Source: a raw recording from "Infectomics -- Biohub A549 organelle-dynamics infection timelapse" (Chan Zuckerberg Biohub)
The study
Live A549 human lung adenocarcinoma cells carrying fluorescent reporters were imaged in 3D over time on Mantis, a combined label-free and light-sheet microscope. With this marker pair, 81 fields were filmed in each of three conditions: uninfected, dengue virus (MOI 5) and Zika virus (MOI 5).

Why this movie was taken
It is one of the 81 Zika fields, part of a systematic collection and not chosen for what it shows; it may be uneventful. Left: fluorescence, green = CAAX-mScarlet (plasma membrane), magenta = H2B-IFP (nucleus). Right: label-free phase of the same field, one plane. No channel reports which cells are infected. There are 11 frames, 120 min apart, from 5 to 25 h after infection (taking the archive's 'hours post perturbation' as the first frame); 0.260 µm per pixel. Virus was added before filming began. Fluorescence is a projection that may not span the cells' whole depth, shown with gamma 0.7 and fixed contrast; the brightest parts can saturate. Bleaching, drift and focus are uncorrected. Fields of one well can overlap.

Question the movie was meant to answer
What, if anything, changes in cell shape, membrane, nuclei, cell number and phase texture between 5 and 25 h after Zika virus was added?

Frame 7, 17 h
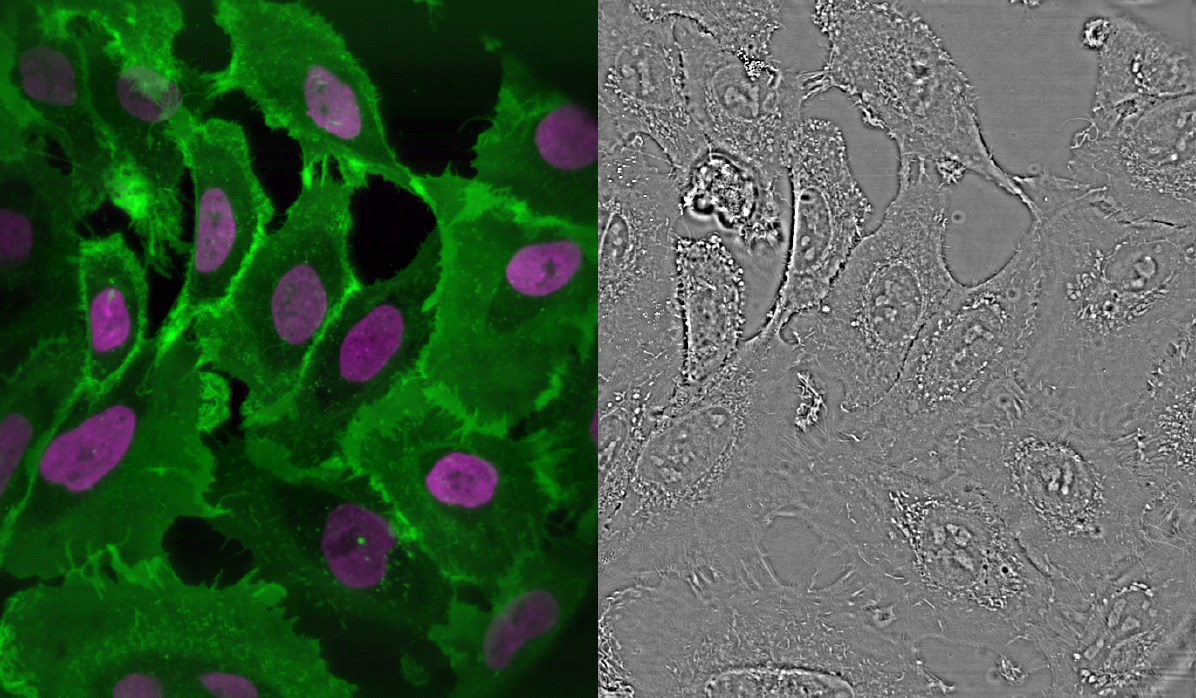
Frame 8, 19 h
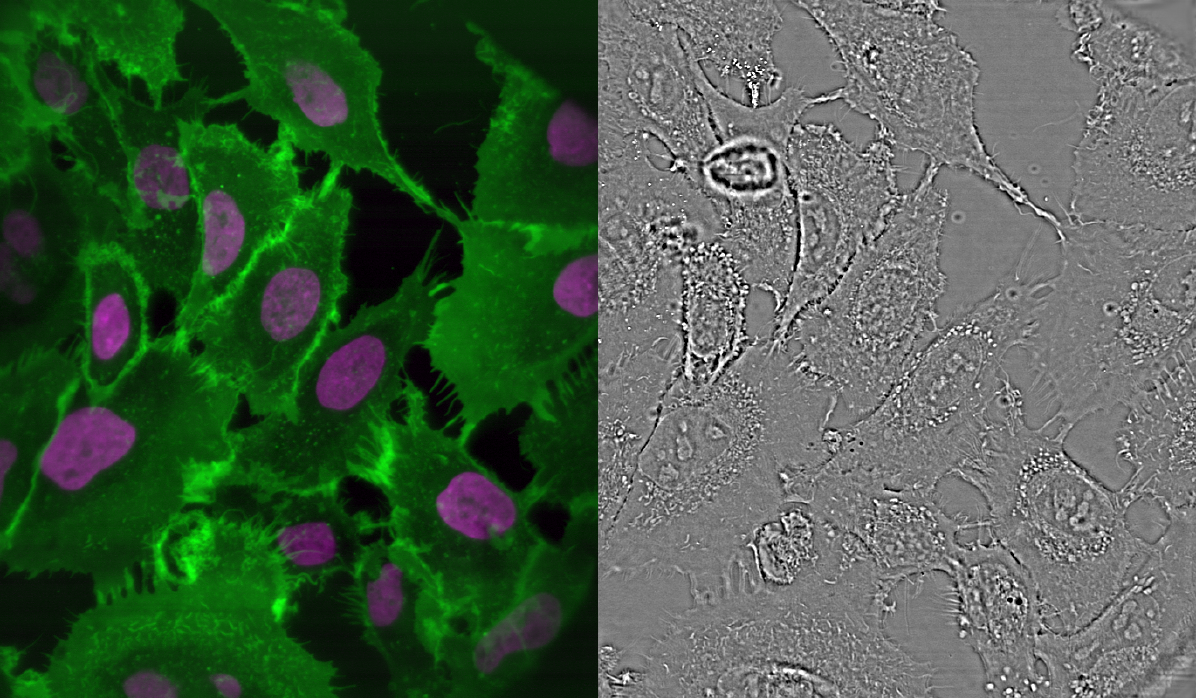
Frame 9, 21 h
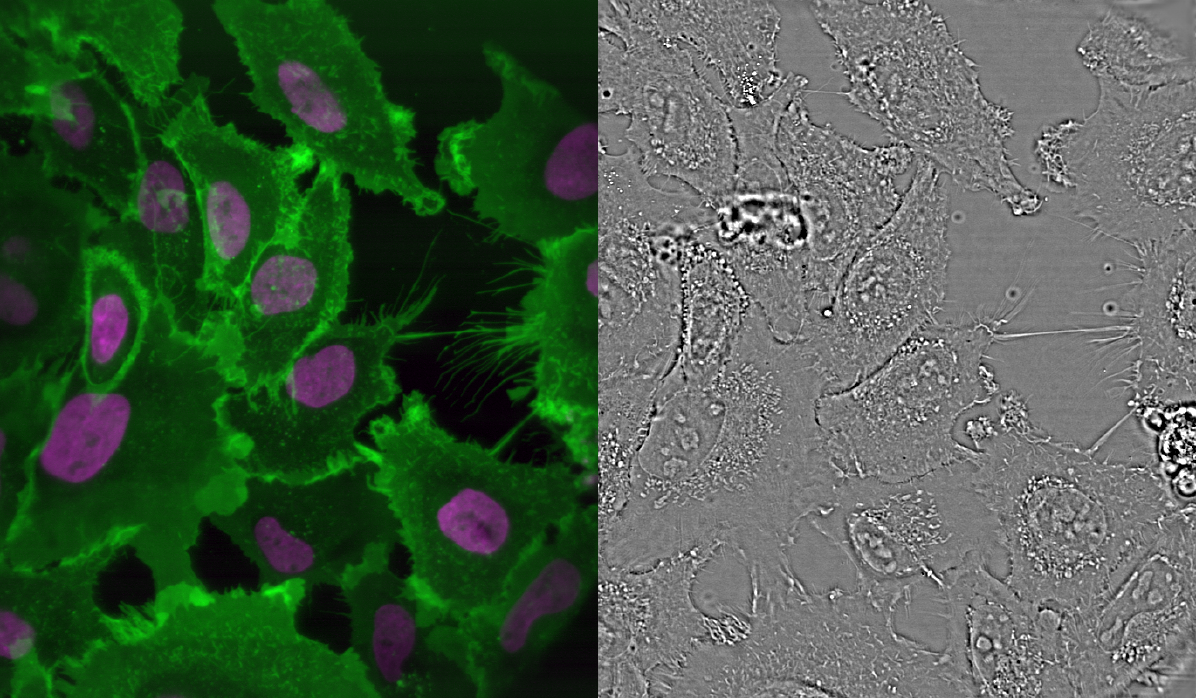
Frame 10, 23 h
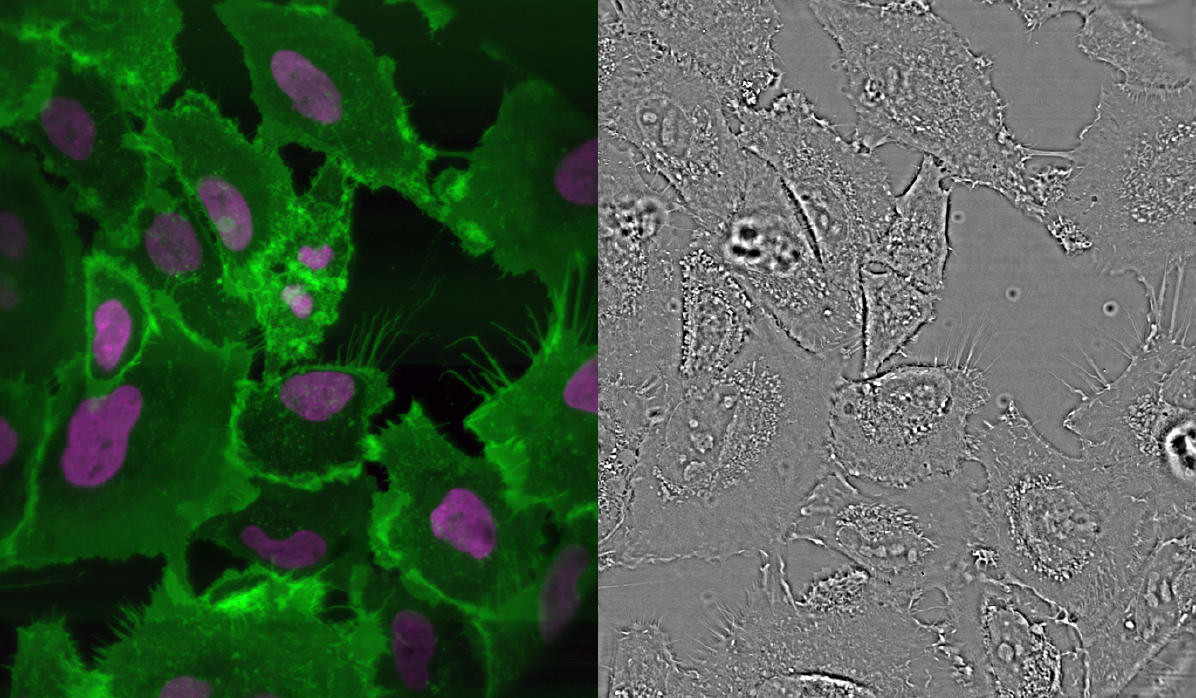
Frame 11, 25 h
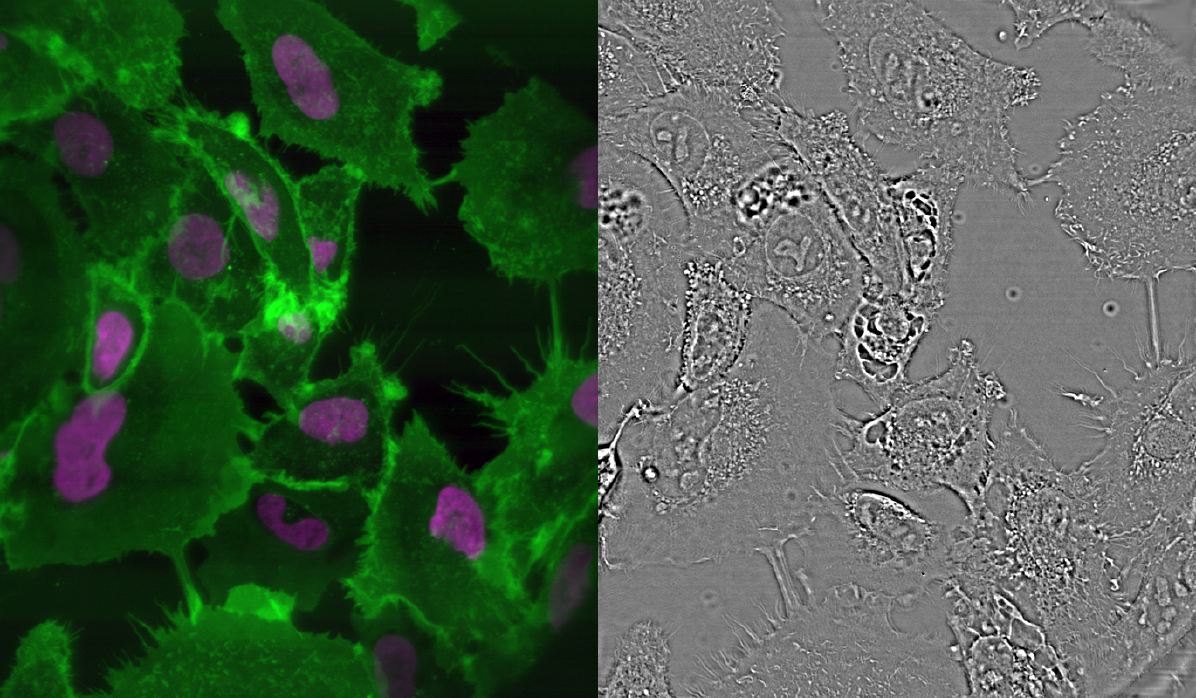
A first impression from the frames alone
Late perinuclear vacuolation in a minority of cells. Seen: at 25 h, phase shows dark, bright-rimmed pockets packed around nuclei in a few cells, while most neighbours keep only fine granules. No earlier frame shows this in these cells. The archive comparison in the notes found about 40 compact pockets in each of three Zika fields against 10 to 12 in each of three uninfected fields. Known: Zika causes ER-derived vacuolation in other cells. Inference: these may be infected cells entering a vacuolating, paraptosis-like state. Macropinosomes, swollen lysosomes or stress remain possible.

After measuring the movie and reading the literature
Zika fields develop large bubbles around nuclei
In three Zika-exposed fields of one well, at least 10 lung cells formed large bubbles beside or around the nucleus between 19 and 25 hours, while none of this form was seen in two uninfected fields; which cells were infected and what the bubbles are made of were not tested.

Untested first: no viral, ER or lysosome marker, no other focal plane, no second well and no blind score is available. Infection, cause and origin of the pockets are therefore inferred.

What is seen: at 25 h four cells of the main field hold dark, sharply rimmed compartments around or beside the nucleus, while neighbours in the same plane have fine granules. Two of the four already had some at 23 h, so the first reader's 'no earlier frame' is half right. With two other Zika fields, at least 10 cells in 3 of 3 Zika fields show such pockets between 19 and 25 h, against none of this form in 2 of 2 uninfected fields, which have one cluster of round dark droplets. This count is by eye and unblinded.

The detector supports Zika over uninfected (46, 56, 47 pockets against 16, 15 at 25 h) but not Zika over dengue (47). Most dengue hits lie on rounded or blebbing cells, and one edge cell is ambiguous. I make no firm claim of Zika specificity. One Zika field has as many nuclei as the controls but also open gaps; two have fewer, so density is only partly controlled.

Two cells were followed as their pockets grew and merged. In one, area went from 76 to about 190 µm² in 4 h, then stayed. The pockets sit at the outer border of the granular perinuclear zone. CAAX rims were not brighter than nearby cytoplasm in 7 of 8 informative cell-frames; 1 of 8 was, and rims were slightly brighter than interiors in 7 of 8. This leans against fresh macropinosomes without excluding them. Dilated ER is the best guess because it is reported for Zika in other human cells.

Paraptosis is not shown. Two vacuolated cells kept intact nuclei for 4 and 6 h, but the fate of other cells was not traced. In a third, dark area fell from a peak of 2,699 to 1,447 px by 25 h, still above its 518 px at 17 h: shrinkage in 1 of 3 followed cells, not proven recovery.

Could processing make this? Phase is one plane and fluorescence a projection that may not span the same depth. Projection cannot create the phase pockets, but blur can hide CAAX rims, and a plane change could mimic the shrinkage or the sudden onset.

The record reports none of this. The nearest paper opened is PMC7508361, with Zika vacuolation of myoblasts; the original report by Monel et al. could not be opened. What remains is a new case of a known kind, in A549 by label-free phase.

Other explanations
1. Macropinosomes (about 12%): expected to carry CAAX. Against: no bright rim by eye, while a phase bubble beside a cell in 004001 at 17 h does show a bright CAAX ring, so rims can be seen. For: rim exceeded outside in 1 of 8 informative cell-frames (70 against 64), and rim was slightly brighter than the interior in 7 of 8, by 2-7 grey levels. Projection blur and loss of CAAX from old vacuoles are possible.
2. Swollen endosomes or lysosomes (about 13%): no marker, not excluded.
3. Stress, well, light or density effect, not virus (about 20%): one well per condition. Zika 008003 had 27 nuclei against 26 and 28 in controls and still vacuolated, but it has cell-free gaps at 25 h, and the other two Zika fields had 20 and 17 nuclei. So density is not fully matched.
4. Dengue does the same: one field, automatic count equal to Zika at 25 h; specificity to Zika rests on unblinded inspection.
5. Focus or display artefact (about 2%): neighbours in the same plane are sharp and lack pockets; two cells' pockets persist over 3-4 frames.
6. Gaps or overlaps between cells may explain some lower-right edge pockets.

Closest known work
Nearest opened: PMC7508361 (opened in part), human myoblasts with Zika, strong vacuolation and ER changes by EM at 48 h, low caspase activity, read as paraptosis. Same: Zika, large vacuoles, ER setting. Differs: cell type, later time, EM; no single-cell tracking in passages read.
PMC6971992 (opened in part), review: ER-derived vacuoles seen by time-lapse and EM, PI3K/Akt dependence, paraptosis-like death.
PMC7697661 (opened in part): vacuoles in Zika-infected neural progenitors, called autophagic in one passage; says Monel et al. found ER-derived vacuoles in fibroblasts, astrocytes and HeLa.
Monel et al. 2017, PMC5470047: tried, not available; known only through the above. It may already contain the time course, or vacuole fate.
PMC13288479 and PMC7349056 (keyword search inside only): Zika in A549, no match for vacuole words.
PMC11581322 (abstract only): transient vacuolation after BK polyomavirus entry.
Left as new: at most the A549, label-free setting and one cell whose pockets shrank.

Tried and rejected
First detector (>=12 px): 25 h counts Zika 54, 62, 71; uninfected 23, 19; dengue 58; too many false hits. Per-nucleus count (>=3 pockets): Zika 8, 4, 5; uninfected 1, 1; dengue 6; does not separate dengue. In 004001 the count drops to 0 at 17 h just before the rise; the sharpness measure shows no fall there (45.4 against 45.6 at 15 h), but a focal-plane change is not excluded, so the apparent suddenness at 19 h should not be relied on. In the two central cells of the main movie CAAX is 85/76/71 and 93/91/88.5 inside/rim/outside; rim exceeds outside, but bright overlapping membrane makes this uninformative. My earlier wording that one cell lost 'nearly all' its pockets was too strong and is withdrawn. Two Zika fields and one uninfected field were not opened (limit of five).

